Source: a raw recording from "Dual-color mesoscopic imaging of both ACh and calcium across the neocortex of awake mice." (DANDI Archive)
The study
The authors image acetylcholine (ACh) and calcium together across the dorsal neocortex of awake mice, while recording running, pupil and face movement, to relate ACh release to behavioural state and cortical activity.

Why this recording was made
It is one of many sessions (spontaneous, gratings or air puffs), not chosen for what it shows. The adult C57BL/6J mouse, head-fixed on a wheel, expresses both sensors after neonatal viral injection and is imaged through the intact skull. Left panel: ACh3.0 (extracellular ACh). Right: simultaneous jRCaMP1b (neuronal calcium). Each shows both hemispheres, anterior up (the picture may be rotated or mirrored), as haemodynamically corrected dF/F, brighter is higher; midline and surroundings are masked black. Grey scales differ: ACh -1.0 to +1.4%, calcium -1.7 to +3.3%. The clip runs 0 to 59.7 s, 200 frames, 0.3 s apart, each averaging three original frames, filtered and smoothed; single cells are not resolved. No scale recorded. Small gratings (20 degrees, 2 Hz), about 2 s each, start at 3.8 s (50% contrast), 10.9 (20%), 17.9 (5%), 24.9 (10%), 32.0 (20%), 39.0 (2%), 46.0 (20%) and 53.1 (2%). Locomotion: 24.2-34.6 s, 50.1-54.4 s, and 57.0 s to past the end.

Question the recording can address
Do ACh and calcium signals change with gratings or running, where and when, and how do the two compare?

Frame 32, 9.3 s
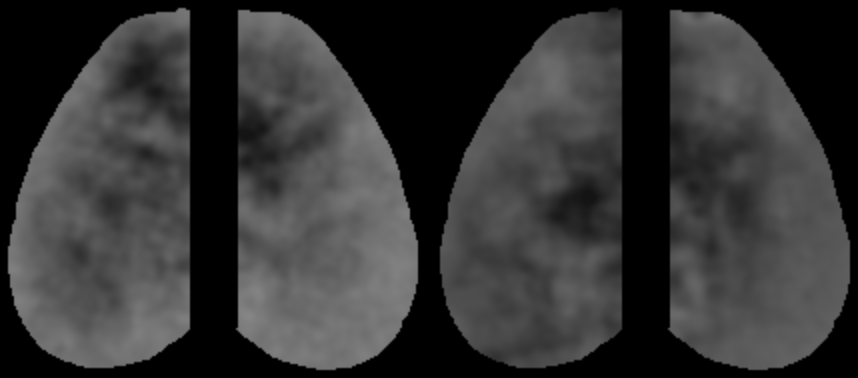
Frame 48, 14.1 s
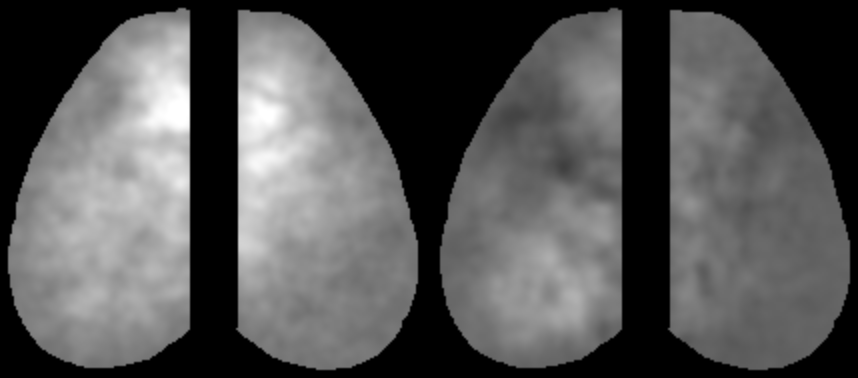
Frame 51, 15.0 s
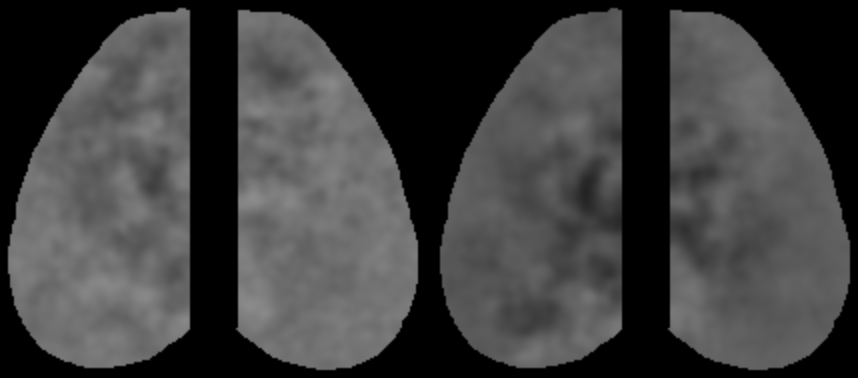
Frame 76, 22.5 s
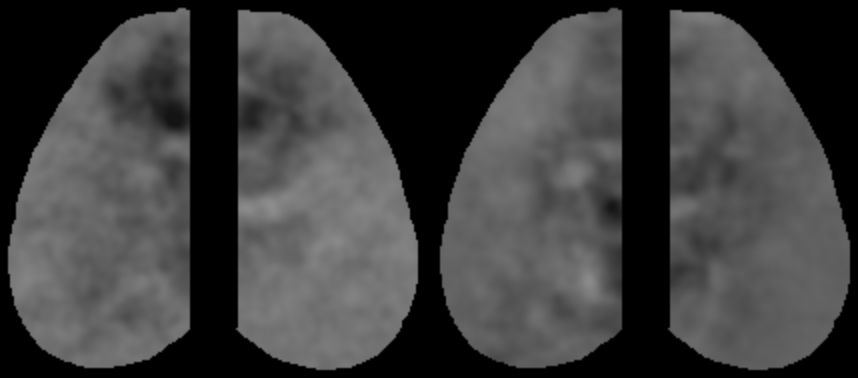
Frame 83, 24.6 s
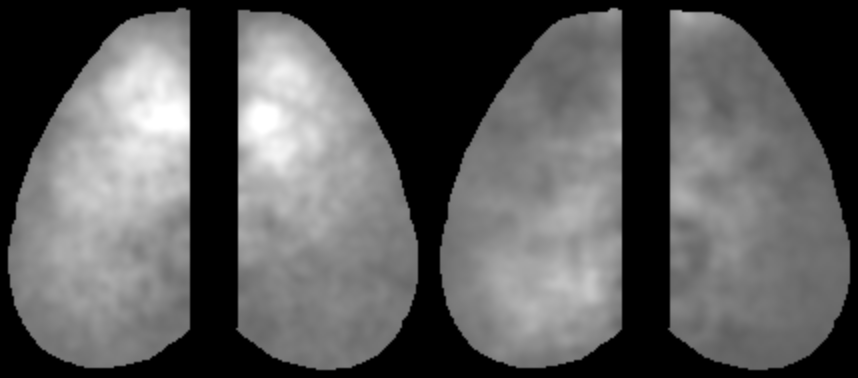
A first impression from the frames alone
Frontal neurons become active a fraction of a second before several resting ACh pulses. Seen in frames and notes: at 10.2 s frontal calcium is raised in both hemispheres while ACh is low everywhere, 0.6 s before the ACh rise at 10.8 s. At 40.8 s frontal calcium is again somewhat raised on both sides, over low posterior calcium and an ACh low at the scale floor, one frame before the 41.1 s jump. Note 3 puts the frontal calcium peak at 4.5 s, before the ACh pulse at 5.1 s. The summary found no consistent order, but it correlated signals within the same area, which would miss a frontal lead over a pulse in a neighbouring territory. Known: prefrontal cortex projects to basal forebrain. Inference: frontal activity may help trigger the cholinergic burst, or both may follow an unseen facial movement, with slower ACh3.0 adding lag. The 2.7 and 45.0 s pulses show no clear frontal lead, so this may hold for only some pulses or be chance.

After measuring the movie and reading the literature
Frontal activity does not reliably precede acetylcholine pulses
In resting mice, frontal brain activity was unusually high just before only 4 of 26 brief acetylcholine pulses, too few to tell from chance, so these recordings do not show that frontal activity leads them.

The claim is that frontal neurons become active a fraction of a second before resting acetylcholine (ACh) pulses, perhaps because frontal cortex calls on the basal forebrain. Tests of cause (face video, silencing, full-rate data) could not be run, so only timing is judged.

Two of the three cited examples are visible. At 10.2 s frontal calcium rises about 0.75% in one frame while ACh sits at its floor for two frames. At 4.5 s frontal calcium peaks before the 5.1 s pulse, but posterior calcium rises as much. At 40.8 s there is a small step up in frontal calcium, but its level is ordinary.

The pattern does not generalise. Of 26 resting pulses in six movies and three mice, 4 exceed the 95th percentile of resting frontal leads, with 1.5 expected (p=0.064), and the mean lead is 0.09 SD (p=0.33). The 20 pulses outside this movie give 0.01 SD (p=0.48), and 0 of 7 in the same mouse's other movies stand out. Frontal bumps are followed by a pulse within 0.3-0.6 s in 2 of 10 cases here and 2 of 34 elsewhere, about chance. The same method clearly finds a calcium rise in the same frame as the pulse, largest in parietal and posterior cortex. It would recover a 0.5 SD lead before every pulse, but not one before half of them.

Several measurements lean the other way. In this movie alone 2 of 6 pulses exceed the 95th percentile (p=0.041), though they were the ones picked. A stricter null, excluding times near pulses, brings the one-frame frontal lead to p=0.066. In the same mouse's other 7 pulses frontal calcium, relative to the whole, is raised 0.9-1.2 s before onset (p=0.002), in a window chosen after looking; this movie shows the opposite sign. Posterior calcium one frame before onset is raised over 26 pulses (p=0.025), so any general early rise is not specially frontal.

Averaging three frames into 0.3 s, interleaved colours, smoothing and a 60 s excerpt limit the timing. They could spill a pulse-time rise into the frame before, or hide a shorter lead, but would not create the two-frame 10.2 s rise. The excerpt, with only six pulses, could easily give an impression of a pattern.

Published work shows ACh following facial twitches and cholinergic axons rising with them. A shared movement or arousal event is my inference for the same-frame signals. The source paper could not be opened. What remains is a negative result over 26 pulses, with a minority effect not excluded.

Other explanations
1. Frontal activity triggers most pulses. Against: 22 of 26 pulses show no unusual lead; group mean at null. About 2%.

2. Frontal activity triggers a minority. For: 4 of 26 above the 95th percentile (p=0.064). Against: the cited ones were selected; 0 of 7 in the same mouse's other movies; the forward test is at chance. About 7%; a half-of-pulses effect of 0.5 SD would be missed.

3. An unseen facial movement drives frontal calcium, then ACh, in a minority. For: ACh follows face movements in print. Untested: no face video. About 8%, separate from rival 2.

4. Any calcium lead is posterior, not frontal. For: posterior calcium one frame before onset is 0.50 SD over 26 pulses (p=0.025; 0.001 with the stricter null), and 0.42 over 20 (p=0.049). Against: 0 of 26 exceed the 95th percentile with the resting null; uncorrected; 0.3 s averaging can spill a pulse-time rise into the frame before. It competes with the frontal claim rather than explaining the 10.2 s event.

5. ACh3.0 lag. Pulses rise in one or two frames, and ACh rose before the large calcium burst at the 50 s run, so a 0.6 s lead is not explained. A lead of one frame or less could be. About 2%.

6. Grating response. Averages flat in main and other2, inconclusive in other3; 10.2 s precedes the grating at 10.9 s. About 1%, though possible for 4.5 s.

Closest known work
Nearest opened: PMC13251989 (passages). Same: brief spontaneous ACh transients at rest, larger in prefrontal than auditory cortex. They follow facial twitches. Differs: fibre photometry, no simultaneous cortical calcium map in the passages read, no test of a frontal lead.

PMC10238096 (passages opened): cholinergic axons rise sharply at twitches and whisking across dorsal cortex. Differs: axon calcium; no frontal-calcium-before-ACh test seen.

PMC12124396 (passages opened): isocortex gives excitatory input back to basal forebrain cholinergic neurons that project to ACA. It makes the route plausible and says nothing about timing.

PMC10661869 (source paper): could not be opened.

Left as new: nothing positive. Only a negative test of a frontal lead over 26 resting pulses.

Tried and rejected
- Cross-correlation at rest: frontal slightly later than ACh in main, other2 and other5; peak at zero lag in main, other2 and other6; frontal leads in other3 and other4 (25 resting frames). Not consistent.
- Forward test from frontal bumps: main 2 of 10, others 2 of 34; at chance.
- Antero-lateral, lateral-strip, medial frontal, frontal minus global, frontal minus parietal: no lead at one or two frames over 26 pulses with the ordinary null.
- Frontal minus global at 0.9-1.2 s before: raised in 7 same-mouse pulses (p=0.002), opposite in main; post hoc.
- Pulse-triggered maps: warm frontal pixels at -2 frames for the 3 cited pulses, blue for the other 3, near zero elsewhere.
- Stricter null excluding times near pulses: it lowers the null mean and raises every region, posterior most.
- Steady posterior-to-frontal order: not consistent.

